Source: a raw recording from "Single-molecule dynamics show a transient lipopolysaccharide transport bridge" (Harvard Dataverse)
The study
The authors film single dye-labelled subunits of the LPS transport machine (LptA, B, C, D or E) in bacteria, inferred to be live Escherichia coli. These proteins carry LPS from the inner to the outer membrane. Fast recordings are for tracking, slower ones for spot lifetimes; other sets have induced LptC variants or LpxC inhibition.

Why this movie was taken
It is one of many fast tracking recordings of the different subunits, collected to compare how they move. Here the periplasmic subunit LptA is labelled (tag and exact dye unknown), in untreated cells with no stimulus. Single grey panel, TIRF, so only the cell side next to the coverslip is lit; cell outlines are not shown. 150 frames, 0.10 s apart, 0 to 15.2 s, are the start of a 41 s recording. The spot-rich crop is 30.7 µm wide, 0.080 µm per pixel after 2x enlargement, lightly smoothed and background-subtracted, with fixed contrast (brightest objects saturate) and no bleach or drift correction. Spots are diffraction-limited; they may vanish by bleaching, blinking or leaving the lit zone, and some may be dye stuck to the glass.

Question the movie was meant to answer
How do individual labelled LptA spots behave over time in untreated cells: do they move or stay in place, and how long are they visible?

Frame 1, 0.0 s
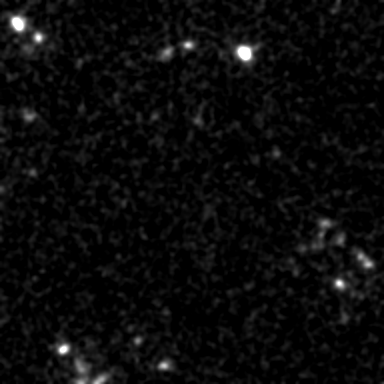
LptA is the periplasmic part of the machine that carries LPS to the cell surface. From other work, the LptB₂FG ATPase extracts LPS from the inner membrane and passes it to LptC. LptA then joins LptC to LptD through matching β-jellyroll folds, forming a bridge along which ATP hydrolysis pushes a file of LPS molecules to LptDE, which inserts them into the outer membrane. LptA has no membrane anchor, so it should exist as freely diffusing protein and as bridge-bound protein held by its partners. Tracking probes that difference: a free periplasmic protein could wander roughly a micrometre in 0.1 s and blur, whereas LptA in a bridge should stay compact and move little.

At the start, labelled LptA is sparse, with roughly a dozen clear spots. Several are compact enough to suggest molecules that are slow or held in place, while fainter, smeared signals could be mobile LptA, overlapping molecules or molecules deeper in the lit zone. Neighbouring signals grouped within a few micrometres, at lower right and lower left, probably share one cell or adjoining cells, though no outlines confirm this. The few saturating spots may hold several dyes or be dye stuck to glass. One frame cannot yet show motion or lifetime.

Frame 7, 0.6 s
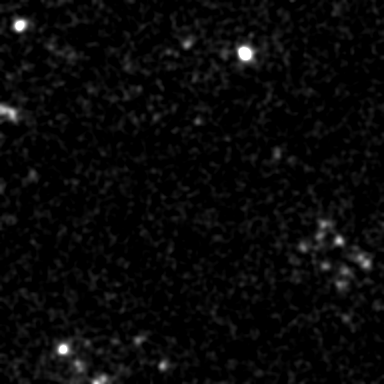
LptA is showing two behaviours. Most clear spots hold position across all seven exposures: the pair at lower centre, several in the lower-right cluster and the very bright ones. A freely diffusing periplasmic protein should not stay so compact, so these molecules are probably held, plausibly in bridges, though the brightest could still be dye on glass.

Other signals turn over quickly. The partner of the upper-left bright spot falls to about a third within 0.1 s as weaker, blurred signal appears roughly 0.8 µm further in, so it may have moved off or gone dark. The left member of the upper-centre pair fades within about 0.2–0.3 s. One lower-right spot drops by nearly half near 0.3 s and then holds the lower level in place, as expected if one of two dyes bleached or blinked, or one LptA left. A spot nearly 5 µm inward of the upper-left one lasts a single exposure at 0.5 s.

At the left edge, one LptA stays put until 0.5 s while a second signal enters the view. By 0.6 s the first site is empty and a smear over 1 µm long lies nearby, probably mobile LptA. Whether the held molecule was released or simply went dark is unclear.

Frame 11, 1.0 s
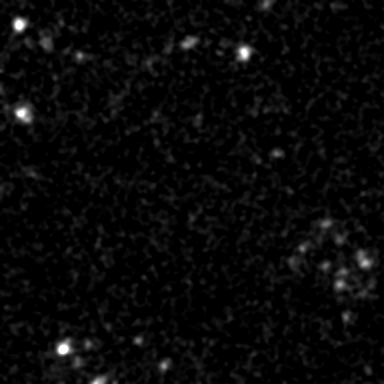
Mobile and held LptA still coexist, but the left-edge signal now looks less simple than one runaway molecule. The smear becomes two weaker signals at 0.7 s, so it may have been two LptA molecules all along. Both nearly fade by 0.8 s. The compact signal at 0.9 s is back within about 0.2 µm of the site held until 0.5 s, yet the saturating one at 1.0 s is centred about 0.7 µm away from it. LptA may have rebound or lit up again at the old site and then been joined or overtaken by a brighter mobile molecule, but such brightness also fits several dyes together or a loose particle meeting the glass. The gap prevents linking either signal to the earlier molecules.

Nearly 5 µm inward of the upper-left spot, LptA is visible from 0.7 s and stays through 1.0 s, varying in brightness and shifting perhaps half a micrometre: too slow for free periplasmic diffusion, so probably loosely held or moving with a membrane-bound partner.

The lower-centre pair and most of the lower-right cluster stay put, although one cluster member dims at 0.9 s. The very bright upper-centre spot also weakens from 0.8 s, as bleaching or blinking of one of several dyes would do.

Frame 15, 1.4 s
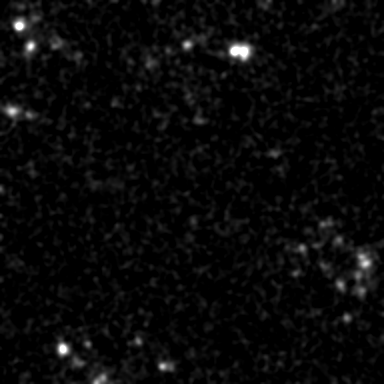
The left-edge signal behaves as at least two mobile LptA signals, which weakens the idea of one loose particle on glass. After saturating at 1.0 s, it spreads at 1.1 s into a dimmer patch nearly 2 µm long, then separates into two spots about 2.4 µm apart at 1.2 s. The outer one, if it is the same molecule, moves roughly 1 µm by 1.3 s and then barely shifts by 1.4 s, when a fainter neighbour appears. Probably periplasmic LptA is alternating between free diffusion and brief slowing or capture, but 0.1 s gaps leave identities uncertain.

Another LptA becomes visible beside the very bright upper-centre spot. It is a shoulder at 1.1 s, resolved about 0.7 µm away at 1.2 s, and saturated by 1.3 s. Holding there fits recruitment to a bound site, though dye recovery or entry into stronger illumination could look the same. Below the upper-left spot, a compact LptA brightens abruptly at 1.4 s.

The lower-centre pair and several lower-right LptA signals remain in place, still consistent with longer-lived binding.

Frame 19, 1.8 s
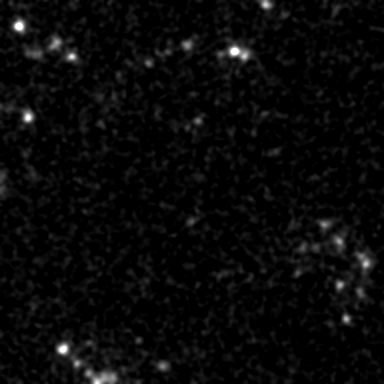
LptA at the left edge probably shows the clearest capture so far, and at a site that has been occupied before. The outer signal is gone by 1.5 s, while the inner neighbour stays within about 0.2 µm from 1.4 to 1.8 s and brightens until it saturates, on the same site that held signal until 0.5 s. A faint smear lies on its outer side at 1.7 s. Capture of mobile LptA, or tighter immobilisation, would concentrate light this way, but dye recovery, a second LptA or movement deeper into the lit zone would too.

Well inward of the upper-left spot, a faint LptA signal already present at 1.4 s brightens sharply at 1.7 s and shifts only about 0.4 µm by 1.8 s, so it too looks restrained. The LptA just below the upper-left spot, compact at 1.4 s, almost vanishes by 1.5 s. Weak signal returns nearby and spreads over about 1 µm by 1.8 s, probably mobile LptA.

The original, very bright upper-centre LptA drops in place between 1.7 and 1.8 s while its newer neighbour stays saturated, and the lower-centre pair dims in place. Loss without drift favours bleaching, blinking or loss of a molecule over gradual movement. Several lower-right LptA signals persist.

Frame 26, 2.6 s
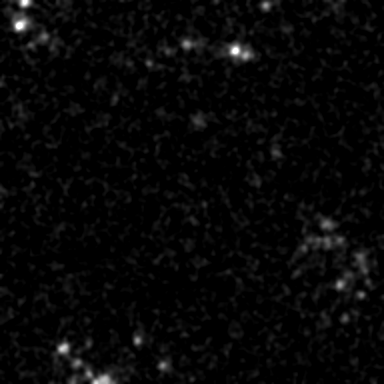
LptA at the left edge probably goes from held back to mobile, or simply goes dark. The molecule keeps its site from 1.8 to 2.2 s, despite a sharp dip at 1.9 s, then at 2.3 s its signal stretches outward into a patch about 1 µm long, is faint by 2.4 s and gone by 2.6 s. Release into the periplasm would do this, but weak signal on its outer side from 1.9 s means a second LptA may explain the stretching.

The compact LptA well inward of the upper-left spot behaves differently: it stays within about 0.1 µm until 2.3 s and vanishes by 2.4 s without visible drift, so bleaching, blinking and rapid unbinding all fit. Its neighbour saturates at 2.0 s, is dark at 2.1–2.2 s and returns to within about 0.2 µm at 2.3 s, favouring blinking or rebinding, then spreads and weakens.

A saturated LptA signal appears at the upper-left border within one exposure at 2.0 s and stays, as recruitment to a bound site or recovery of a dark dye would do. The outer lower-left LptA, saturated until 2.0 s, starts to dim in place. The upper member of the lower-centre pair brightens again in place by 2.6 s, so its earlier dimming was not permanent bleaching.

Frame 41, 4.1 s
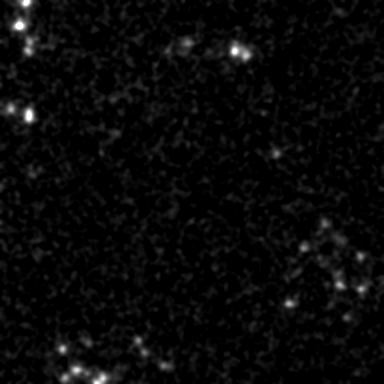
LptA at the left edge keeps alternating between spreading and concentrating at one preferred place. A weak spot at that site at 2.9 s blurs by 3.1 s, a compact signal is back on it at 3.2 s, and the site is dark at 3.3–3.4 s. From 3.5 s signal gathers within about 0.3 µm of it, while other LptA lies 1–1.5 µm away at 3.7–3.8 s, and by 4.1 s it saturates with a second LptA about 1.5 µm off. Repeated capture of mobile LptA would fit, as would dye blinking or a change in depth, because different molecules cannot be told apart.

Below the upper-left spot, LptA is compact from 2.9 s, saturates at 3.1 s and is gone by 3.3 s; a signal returns about 1.1 µm away at 3.8–4.0 s, so its binding, if any, is brief.

The outer lower-left LptA loses roughly half its signal by 3.0 s and then holds a steady lower level at the same site, which fits bleaching or loss of some of several dyes better than movement.

In contrast, one lower-right LptA stays within about 0.2 µm throughout, a candidate for bridge-bound protein. The weaker upper-centre neighbour brightens briefly at 3.2 s and otherwise fluctuates in place. A third LptA joins the lower-centre pair at 3.9 s and is present at 4.1 s.

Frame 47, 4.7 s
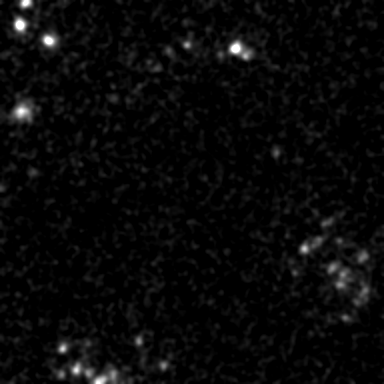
LptA at the left edge gives a clearer sequence than before, from held to probably mobile. The compact signal stays within about 0.1 µm from 4.1 to 4.6 s, while its outer neighbour fades by 4.3 s. At 4.7 s it broadens and shifts about 0.6 µm within one exposure. Release into the periplasm would do this, and the spreading argues against simple bleaching. However, a shift of the bound complex or particle, or a second LptA, remains possible, since the saturated signal may hold several dyes.

Below the upper-left spot, LptA keeps its site until 4.5 s and is gone by 4.6 s. Another appears about 1.8 µm away and saturates at 4.7 s. Both places had signal at 4.4 s, so this is probably two molecules rather than one hop. Further inward, a diffuse LptA patch appears only at 4.3–4.4 s, as expected for brief passage through the lit zone.

The inner member of the lower-centre trio disappears by 4.2 s, while the other two stay. One lower-right LptA also keeps its site, though dimmer.

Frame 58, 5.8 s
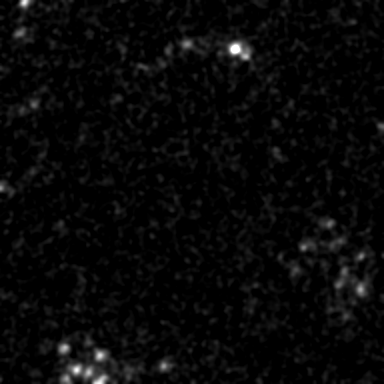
LptA at upper left shows the sharpest loss so far. The very bright spot there, fixed since 0.0 s, gains a second signal about 0.8 µm away by 5.3 s, dims at 5.4 s and is gone by 5.5 s. In the exposure where it dims, an LptA signal saturates about 3 µm inward, then fades by 5.6 s. Release of held LptA followed by brief slowing elsewhere in the periplasm would fit, but the inward place was also lit at 4.8 s, so bleaching, blinking or detachment of dye plus an unrelated arrival fit as well.

LptA at the left edge now looks predominantly mobile, supporting the earlier reading of release, but more than one molecule is involved. The broadened signal is two spots about 1 µm apart by 4.9 s and weak signals scattered over about 2 µm at 5.1 s. A bright, stretched signal returns at 5.3 s, then becomes a dim streak nearly 2 µm long at 5.4 s. Periplasmic diffusion with only brief slowing would do this, although dye blinking could contribute.

The upper member of the lower-centre pair, visible almost continuously since the start, dims at 5.5 s and is gone by 5.6 s without visible drift. Bleaching, blinking or unbinding all fit; its partner stays. Several lower-left LptA signals also hold their sites, and another is bright among them by 5.8 s.

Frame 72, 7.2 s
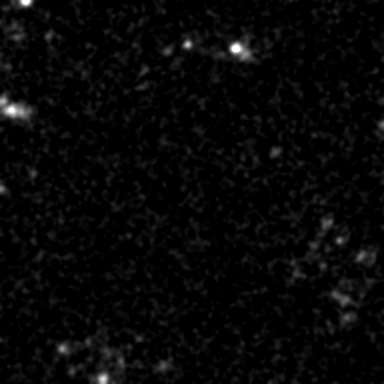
LptA occupancy is thinning at lower left. Of the six or so compact signals there at 5.8 s, most fade where they stand over the next second, and only the outer-left and bottom-edge ones are clear at 7.2 s. Going dark without visible drift suits bleaching, blinking or unbinding followed by diffusion too fast to see. At lower right, the LptA that was brightest at 5.8 s likewise disappears by about 6.3 s, and a neighbour that had kept one site since 0.0 s goes dark in one exposure at 7.2 s: a compact LptA visible for about 7 s, as a bridge-bound molecule could be, ending in a single step.

At upper left, LptA signal is back within about 0.2 µm of the site lost at 5.5 s only at 6.2–6.3 s, so blinking or a brief rebinding there is possible.

LptA at the left edge still looks intermittently restrained. A weak signal holds one place from 5.8 to 6.3 s, about 1 µm from the site used before; by 6.5 s signal lies on that earlier site, and it is a faint streak at 6.7 s. A compact, saturated spot is there at 7.0 s, but at 7.2 s the signal peaks about 1.3 µm further out, with a trailing smear and a second spot beside it. Brief capture then release is plausible, though several LptA molecules probably contribute. The upper-centre signals persist.

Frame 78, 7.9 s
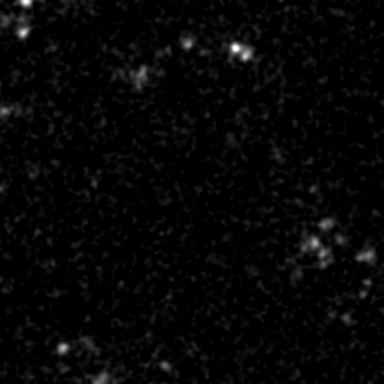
One LptA, in the string of sites leading away from the upper-centre group, probably passes briefly through a restrained state. Only faint signal lies there, about 5 µm from the left-hand upper-centre LptA, at 7.4–7.5 s. A compact bright spot forms at 7.7 s, then broadens at 7.8 s into a dim patch nearly 2 µm long that stays centred nearby at 7.9 s. Motion within each exposure explains that spreading better than bleaching, and the lack of net escape fits diffusion confined to one cell's periplasm. Several LptA molecules could contribute.

Below the LptA at the upper-left border, another appears at 7.4 s, is compact by 7.5 s and keeps its site through 7.9 s, within about 0.2 µm of a place lit briefly near 6.0 s. That fits recruitment into a complex, though dye recovery could look the same.

LptA at the left edge loses its saturated signal by 7.3 s, then alternates between smear, compact spot and, at 7.8 s, two spots about 1 µm apart, as before. The lower upper-centre signal strengthens in place beside its bright partner. The outer lower-left LptA holds its site, and a rightmost lower-right signal strengthens at 7.3 s and stays, while the lower-right LptA lost at 7.2 s remains dark.

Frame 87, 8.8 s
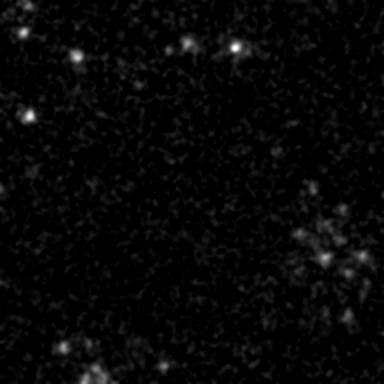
LptA shows its cleanest arrival and one of its cleanest losses in this second. At lower right, a site dark since 0.0 s lights up between 8.0 and 8.2 s and then keeps its place and brightness through 8.8 s. Recruitment of LptA to a bound site would do this, as would recovery of a dark dye. At the upper-left border, the LptA fixed since 2.0 s drops between 8.0 and 8.2 s without visible drift, after about 6 s; bleaching, blinking or unbinding all fit.

LptA at the left edge probably settles again at its restrained site. Weak signal near the border at 7.9 s gives way to a compact spot about 2 µm inward at 8.0 s, which then keeps its place within about 0.1 µm at 8.2, 8.4 and 8.5 s. At 8.6 s a curved smear nearly 2 µm long ends at this site, and the compact spot is back by 8.8 s. A mobile LptA passing a held one would fit, as would brief release and recapture.

Well inward of the upper-left spots, two LptA signals about 1 µm apart are visible at 8.3 s; one of these places dims and is bright again by 8.7 s, within about 0.3 µm, so blinking or rebinding fits.

The lower upper-centre LptA fades in place from 8.5 s while its bright partner persists. Lower-left LptA reappears from 8.0 s near the bottom edge, so the earlier thinning was temporary, favouring blinking or exchange over permanent bleaching alone.

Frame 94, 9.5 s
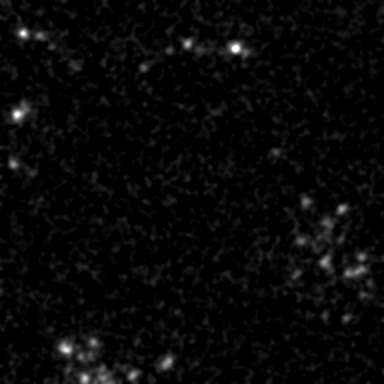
LptA at the left edge probably passes from held to mobile and slows again about 1 µm away. The compact signal keeps its site within about 0.2 µm from 8.8 to 9.2 s. By 9.3 s it is faint, while separate signals lie up to 2.5 µm apart. By 9.5 s light concentrates about 1 µm outward of the old site. Release and recapture would fit, but an outer LptA was already visible at 9.2 s, so a second molecule may be the one now held.

Well inward of the upper-left spots, the LptA pair is seen again. The signal elongates at 8.9 s and resolves into two spots about 1.2 µm apart at 9.0 s. Both then fade nearly in place, fitting bleaching, blinking or unbinding.

One lower-centre LptA dims by 9.0 s, recovers at 9.2 s and saturates at 9.4 s near its old site. Several lower-left sites refill by 9.5 s, again favouring exchange or blinking over permanent loss. The lower-right LptA that arrived at 8.1 s keeps its site.

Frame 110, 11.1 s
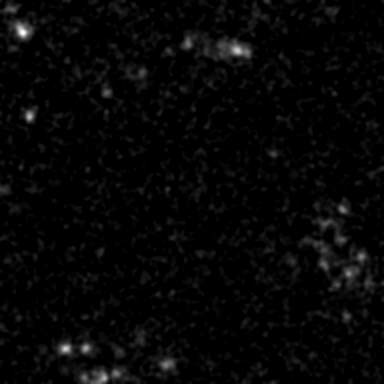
LptA at the left edge probably keeps returning to its restrained site while other LptA moves nearby. The signal that concentrated outward of that site at 9.5–9.6 s is reduced to faint patches by 9.8 s. At 10.0–10.1 s two spots are present, the inner one back on the long-used site and the other saturating about 2 µm away. Signal lies within about 0.2 µm of the site again at 10.6 and 11.1 s, but appears nearly 2 µm away at 10.8 s. Release and recapture would fit, as would blinking of a held LptA with a second molecule passing.

At lower left, the outer LptA dims at 9.8 s, is saturated from 9.9 to 11.0 s and dims again at 11.1 s, without visible drift. Dye recovery or a second LptA binding there would raise the signal, and loss of one dye would lower it.

The bright upper-centre spot weakens by 10.6 s. A diffuse patch about 2 µm long flanks it at 11.1 s, probably mobile LptA passing a held one. Inward of the upper-left spot, one LptA stays within about 0.3 µm from 9.6 to 9.9 s and is gone by 10.2 s, while another further in is visible only at 9.8–9.9 s, so any binding there is short.

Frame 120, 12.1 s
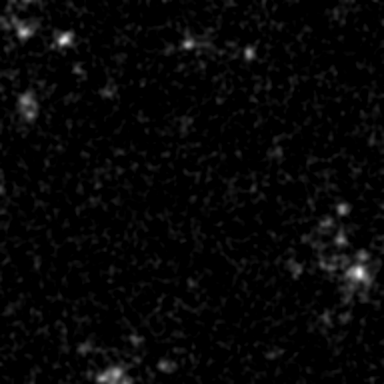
LptA at the upper centre is turning over at two neighbouring sites beside a steady one. The left member of the group keeps its site within about 0.1 µm throughout, a good candidate for bridge-bound protein. Of the two sites to its right, about 0.8 µm apart, the one bright since 1.2 s goes dark by 11.3 s as its neighbour saturates, so LptA may have hopped or the two dyes may simply have changed state. That neighbour weakens by 11.6 s. At 11.8 s both sites are lit and joined in an arc over 1 µm long, at 11.9 s one saturated spot remains, and by 12.1 s only a dim one lies slightly further out. Blinking, exchange or a mobile LptA crossing both sites would do this; such turnover is hard to explain by one steady dye stuck to glass.

At the left edge, one LptA nearly vanishes at 11.6 s and returns to its site. A second, about 2.1 µm away at 11.4 s, is about 1.7 µm away at 11.8 s and 1.1 µm by 12.1 s, probably slowed diffusion.

LptA right of the upper-left spot brightens almost in place from 11.8 s, as recruitment or dye recovery would. A lower-right LptA likewise strengthens from 11.5 s to 12.1 s. The outer lower-left LptA is down to background by 11.2 s, flickers back at 11.9 s and is gone by 12.0 s, without visible drift.

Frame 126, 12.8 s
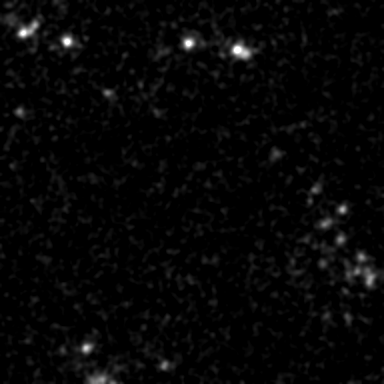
LptA at the left edge probably settles again from diffusion, then goes dark or leaves. A blurred patch about 1 µm long keeps changing shape until 12.4 s and resolves into two spots about 1.4 µm apart at 12.5 s. At 12.6 s light is concentrated in one saturated spot close to the inner one, nearly 1 µm outward of the site used earlier, and by 12.8 s it is much dimmer within about 0.2 µm. The dimming without spreading fits blinking, bleaching of one dye or unbinding, so any capture is very short.

In the upper-centre group, the right-hand LptA stays put while the inner site, dark since 12.1 s, is lit again at 12.5 s and saturates by 12.8 s, as rebinding or dye recovery would do. The left-hand LptA, flanked by diffuse signal at 12.2–12.3 s, rises from its long-held level to nearly twice that within about 0.1 µm, which fits a second dye or LptA at the same place; it is still a good bridge candidate.

The lower-right LptA that strengthened by 12.1 s drops abruptly at 12.3 s, while neighbours hold their sites. One lower-left LptA brightens in place.

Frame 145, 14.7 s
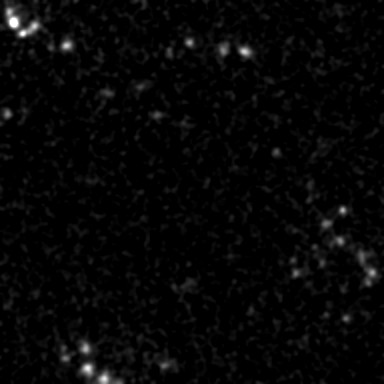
LptA at the upper centre probably exchanges or blinks at restrained sites. Two signals there separate clearly at 13.1 s, but only a faint streak nearly 2 µm long remains at 13.4 s. By 14.2 s a compact spot is back within about 0.2 µm of the right-hand site and it persists at 14.7 s, while the inner site stays dark. Rebinding at a bridge would do this, but so would dye recovery. The left-hand bridge candidate drops at 13.5–13.6 s to about its earlier level and keeps its site, as loss of one of two dyes would leave it.

In the string of sites leading away from that group, LptA appears by 13.4 s, brightens until 13.9 s, blinks off near 14.3 s and fades by 14.7 s, creeping under 1 µm. That is too slow for free periplasmic diffusion, so it is probably tethered to a membrane partner.

Right of the upper-left pair, LptA held since 11.9 s drifts slowly, spreads into two signals about 1.3 µm apart at 14.0–14.1 s, is missing at 14.2–14.5 s and is back by 14.7 s. Motion then loss fits release, with rebinding or a new arrival after it. The upper-left pair itself stays lit throughout, and beside it a further LptA appears at 14.3–14.4 s and is saturated by 14.6 s. Lower-left sites refill, while several lower-right LptA signals hold.

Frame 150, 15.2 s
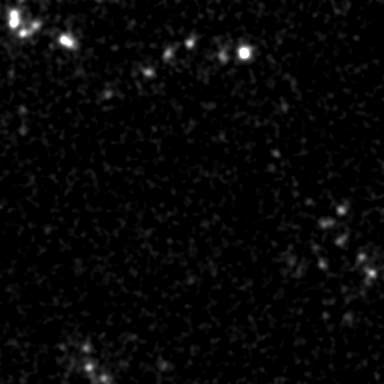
LptA in the string of sites leading away from the upper-centre group gives one of the cleaner mobile-to-held sequences. At 14.9 s a streak about 2 µm long suggests a molecule diffusing during the exposure. At 15.0 s a compact spot lies at one end of it, just under 1 µm from its centre, and stays within about 0.2 µm through 15.2 s, dimming at the last exposure. Capture into a complex is probable, though a separate molecule lighting up remains possible.

LptA at the left edge shows only short stops. Its weak outer signal fades by 14.9 s, and a compact one forms about 2 µm inward at 15.0 s, at a place also lit at 13.5–13.9 s. It is dimmer at 15.1 s and only two faint signals remain by 15.2 s, so any capture there is very short.

LptA also brightens beside or at occupied upper-left and upper-centre sites, as second binding or dye recovery would. Lower-left signals dim in place, and several lower-right ones hold, including the one that arrived at 8.1 s. LptA thus shows both transient and sustained restraint, but bleaching and blinking prevent reading visible time as binding lifetime.

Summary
LptA is the periplasmic link of the LPS bridge. In other work it joins LptC in the inner membrane to LptD in the outer membrane through shared β-jellyroll folds [PMC8727689], and LPS moves along it, powered by LptB₂FG. In this movie LptA shows two behaviours from the first second. Some molecules hold their sites, as bridge-bound LptA would, while others blur over 1–2 µm in one exposure, probably diffusing in the periplasm. At the left edge, LptA repeatedly concentrates and spreads, with apparent release at 2.3 and 4.7 s. In the string of sites leading from upper centre, a compact spot spreads at 7.8 s and a streak at 14.9 s gives way to a compact signal at 15.0–15.2 s, probably capture. Held signals also switch abruptly: the brightest upper-left one is lost at 5.4–5.5 s as signal flares about 3 µm away, and a lower-right site dark until 8.0 s is lit from 8.1–8.2 s to the end. Lower-left sites thin from 5.8 to 7.2 s and partly refill by 9.5 s. The left-hand upper-centre LptA is visible in every exposure. Bridges themselves are not visible, so binding is inferred.

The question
The movie answers partly. LptA both stays in place and moves, clearly enough. Restrained signals shift only about 0.1–0.3 µm, as at the left edge from 4.1 to 4.6 s and 8.8 to 9.2 s. Mobile signals smear or jump 1–2 µm, as at 5.4, 7.8 and 14.9 s. Visible times range from one exposure, through about half a second at the left edge, to about 6 s (upper-left border, 2.0–8.1 s), about 7 s or more (lower right, already lit at 0.0 s and lost at 7.2 s; another lit from 8.1 s and still there at 15.2 s) and the whole 15.2 s. These times are not binding lifetimes: overall signal falls by about 30% across the movie, signals dim and recover in place, neighbours overlap, and molecules can bleach, blink or leave the lit zone. The longest-lived sites outlast the clip.

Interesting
LptA signal returns to the same sites within about 0.3 µm. The left-edge site is lit in roughly 60 of 150 exposures, none after 12.1 s, and a second place about 1 µm away is lit at 5.6–6.3, 9.6–9.9, 13.5–13.9 and 15.0–15.1 s. This could mean stable LptB₂FGC or LptDE platforms that outlast individual LptA molecules. However, in a comparison recording a fixed LptD spot also goes dark and returns in place, where protein exchange is unlikely. Confidence is high for recurrence, low for exchange over blinking. Two-colour imaging with LptD or LptC, with fixed cells as a blinking control, would test it.

LptA that spreads at the left edge often concentrates again within 1–2 µm. Rapid recapture near the release point, or simple confinement to one cell, could explain this. Confidence is low, because several molecules contribute. Faster, sparser tracking with cell outlines, plus an LptA mutant unable to bind LptC or LptD, would help.

Lower-right LptA is mostly dim and fixed, whereas left-edge LptA is mostly mobile. Cells may differ in bridge number or physiological state, but dead cells or glass-bound dye could look the same. In another LptA recording with cell outlines most recurrent spots lie on cells, yet one fixed spot off the cells stays lit for about 6 s, so steadiness alone does not prove binding. Confidence is low to moderate. Brightfield of this field, viability staining and untagged controls would distinguish these.

